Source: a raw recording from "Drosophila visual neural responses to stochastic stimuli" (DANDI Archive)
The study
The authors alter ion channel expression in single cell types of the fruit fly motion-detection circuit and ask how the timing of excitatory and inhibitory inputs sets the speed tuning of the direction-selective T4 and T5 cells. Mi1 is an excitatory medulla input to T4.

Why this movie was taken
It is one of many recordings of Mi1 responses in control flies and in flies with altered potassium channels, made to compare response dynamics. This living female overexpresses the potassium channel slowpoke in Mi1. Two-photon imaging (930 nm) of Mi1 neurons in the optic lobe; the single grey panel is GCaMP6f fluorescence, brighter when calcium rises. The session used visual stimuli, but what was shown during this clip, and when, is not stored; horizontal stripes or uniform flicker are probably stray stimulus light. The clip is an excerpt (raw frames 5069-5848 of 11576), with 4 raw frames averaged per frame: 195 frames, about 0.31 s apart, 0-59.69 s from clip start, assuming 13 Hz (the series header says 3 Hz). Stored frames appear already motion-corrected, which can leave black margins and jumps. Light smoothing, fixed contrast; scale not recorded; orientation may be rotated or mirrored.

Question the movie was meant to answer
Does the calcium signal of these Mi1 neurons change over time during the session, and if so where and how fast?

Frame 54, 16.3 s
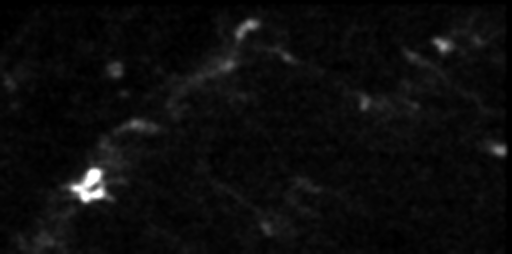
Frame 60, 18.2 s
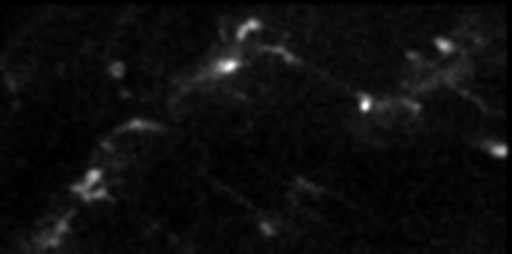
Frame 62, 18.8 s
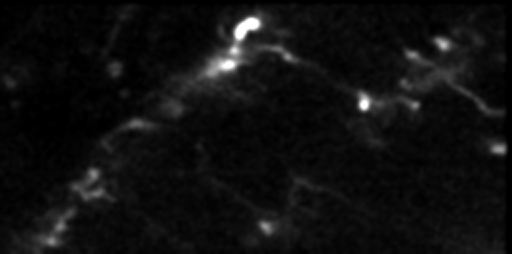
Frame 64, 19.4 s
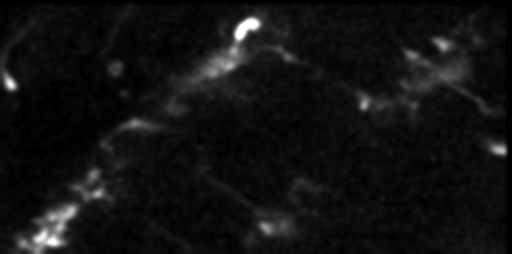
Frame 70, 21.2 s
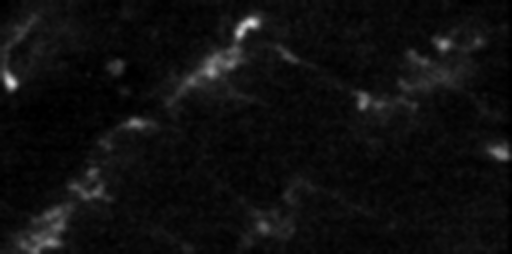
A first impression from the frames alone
Two neighbouring Mi1 arbors switch between joint and independent calcium events. Seen: the cluster reaches the display limit alone at 16.3 s, and the neurite follows only weakly near 16.9 s. Both surge together at 23.1, 32.9 and 40.9 s. At 35.7 s the neurite surges while the cluster stays weak. Lobe shapes hold and the small round profile is steady, so refocusing alone does not explain this. Inference: they are neighbouring columns sharing some input, or compartments of one cell that are recruited conditionally. The background gives no reason for coupling to vary within seconds.

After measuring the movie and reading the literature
Neighbouring fly neurons flash together and apart
Two side-by-side branch clusters in one fly's visual system brighten sometimes together and sometimes alone, but two signals with one constant, partial link would do the same, so there is no sign that the link is switched on and off.

What could not be tested comes first: the arbors cannot be traced to cells in one plane, the stimulus log is missing, and the source paper could not be opened.

The first reader saw correctly, in one pair of arbors in one movie. The branched cluster flashes alone at 16.3 s (5.5 against 0.1 in relative fluorescence), the curved neurite alone at 35.7 s (2.5 against 0.1), and both together at 23.4, 33 and 41 s. In all there are 4 cluster-solo, 3 neurite-solo and 6 joint episodes, with exact counts depending on threshold. Noise is below 0.2. Shapes hold and image shifts are half a pixel or less at the key frames, so focus is an unlikely cause. Clipping blurs amplitude ratios. Averaging four raw frames hides short delays, but cannot make one arbor flash alone for several frames.

The claim that coupling switches within seconds is not supported. The traces correlate at 0.55. Surrogates with one constant coupling give 4.7, 2.9 and 5.1 episodes, and the observed counts fall inside their range at all 9 thresholds. The windowed test caught simulated all-or-none gating in 40 of 40 pairs, and wrongly flagged 13 of 40 ungated ones, so it leans towards finding switching; here it found none. Weaker gating remains possible. The windowed correlation does decline late in the clip, within chance.

Separate footprints and solo events both ways favour two neighbouring Mi1 cells over compartments of one cell, but this is inference.

Loose coupling is not special to this fly: 18 of 31 neighbouring pairs in the control fall below 0.55, against 19 of 26 here, though noise contributes in the dimmer control. The fly differs elsewhere. Stray light shows a stimulus cycle of about 10 s. Hotspots locked to it number 1 of 25 here and 11-22 of 25 in each of five other movies, including two slowpoke flies. Detrending leaves this contrast, and injected responses as large as baseline were recovered in 20 of 25, at half that size in only 9. Weak locking, varied stimuli, an off-screen view or a poor preparation could all explain this. Hotspots are not independent cells.

The nearest paper opened treats neighbouring Mi1 arbors as different cells (PMC6823504); others map Mi1 receptive fields cell by cell (PMC13211874) and assign Mi1 cells to columns (PMC5435463). Solo and joint events in neighbouring arbors are expected from that. The record and abstract do not mention them.

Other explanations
1. Compartments or layers of one Mi1 cell, recruited conditionally: about 18%. For: adjacent, r 0.55, often joint. Against: solo events both ways, separate footprints; two distant arbors joined by a fine process ('mid' and 'far'), which look like one cell, stay coupled at r 0.77. One such comparison only. Not excluded.
2. State-dependent coupling: about 5%. For: windowed r falls 0.65, 0.61, 0.43, 0.27 after a first window of 0.03. Against: inside the surrogate range; the same in stripe and non-stripe epochs, r 0.57 and 0.51. Weak gating is not excluded.
3. Focus or motion: about 2%. Against: small shifts, preserved shapes, silent partner still visible, steady round profile at the key frames. For: the round profile does dip near 7.7, 21.5 and 33.5 s, the last during a joint event.
4. Moving or local stimulus crossing offset receptive fields: cause of the shared part, about 20%. For: a stimulus was cycling. Against: no locking in 24 of 25 hotspots, no consistent sweep order in 3 events. Different stimuli in each epoch would escape this test.
5. Off-target cells, or a poor preparation: cannot be excluded; the movie is sparser and on a different raw scale from the others.

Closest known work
Nearest: PMC6823504 (opened, passages): two-photon imaging of Mi1 at about 13 Hz; arbor ROIs are described as different cells. Differs: voltage and glutamate sensors, full-field flicker, no solo/joint analysis in the passages read.
PMC13211874 (opened, passages): GCaMP6f in Mi1, receptive fields per cell with bar noise; stimulus-averaged, no pairwise events in the passages read.
PMC12672718 (opened, passages): columnar model with spatially limited Mi1 receptive fields; simulation.
PMC5435463 (opened, passages): Mi1 cells assigned to specific columns; anatomy.
PMC6079023 (opened, passages): Mi1 calcium under L1 stimulation; no neighbour comparison.
PMC7485980 (opened, passages): serotonin receptor expression including Mi1; no Mi1 physiology in the passages read.
Left as new: only the description of one pair's solo and joint events, and the absence of detected stimulus locking in one fly.

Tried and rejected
Excess switching: not found at 9 threshold settings, nor with harder clipping. Stripe-dependent coupling: no difference. Stripe strength against cluster or neurite: about 0. Ordered sweep: inconsistent. My earlier view that loose coupling is largely peculiar to this recording is withdrawn: the control has 18/31 pairs under r 0.55, and after subtracting the field mean the medians overlap (main 0.09, other2 0.01, other4 -0.06, other3 0.48, other5 0.53, other6 0.36). What stands out in this movie is the higher contrast of events and the missing stimulus locking. Excerpting and averaging: 4 raw frames per frame (0.31 s) could merge short offsets into 'joint' events and hide lags, but cannot create solo events lasting several frames. One 60-s excerpt limits the event number and could come from an untypical stretch; out-of-plane parts are unseen. Stored motion correction did not shift the key frames. No projection was used beyond this single plane.

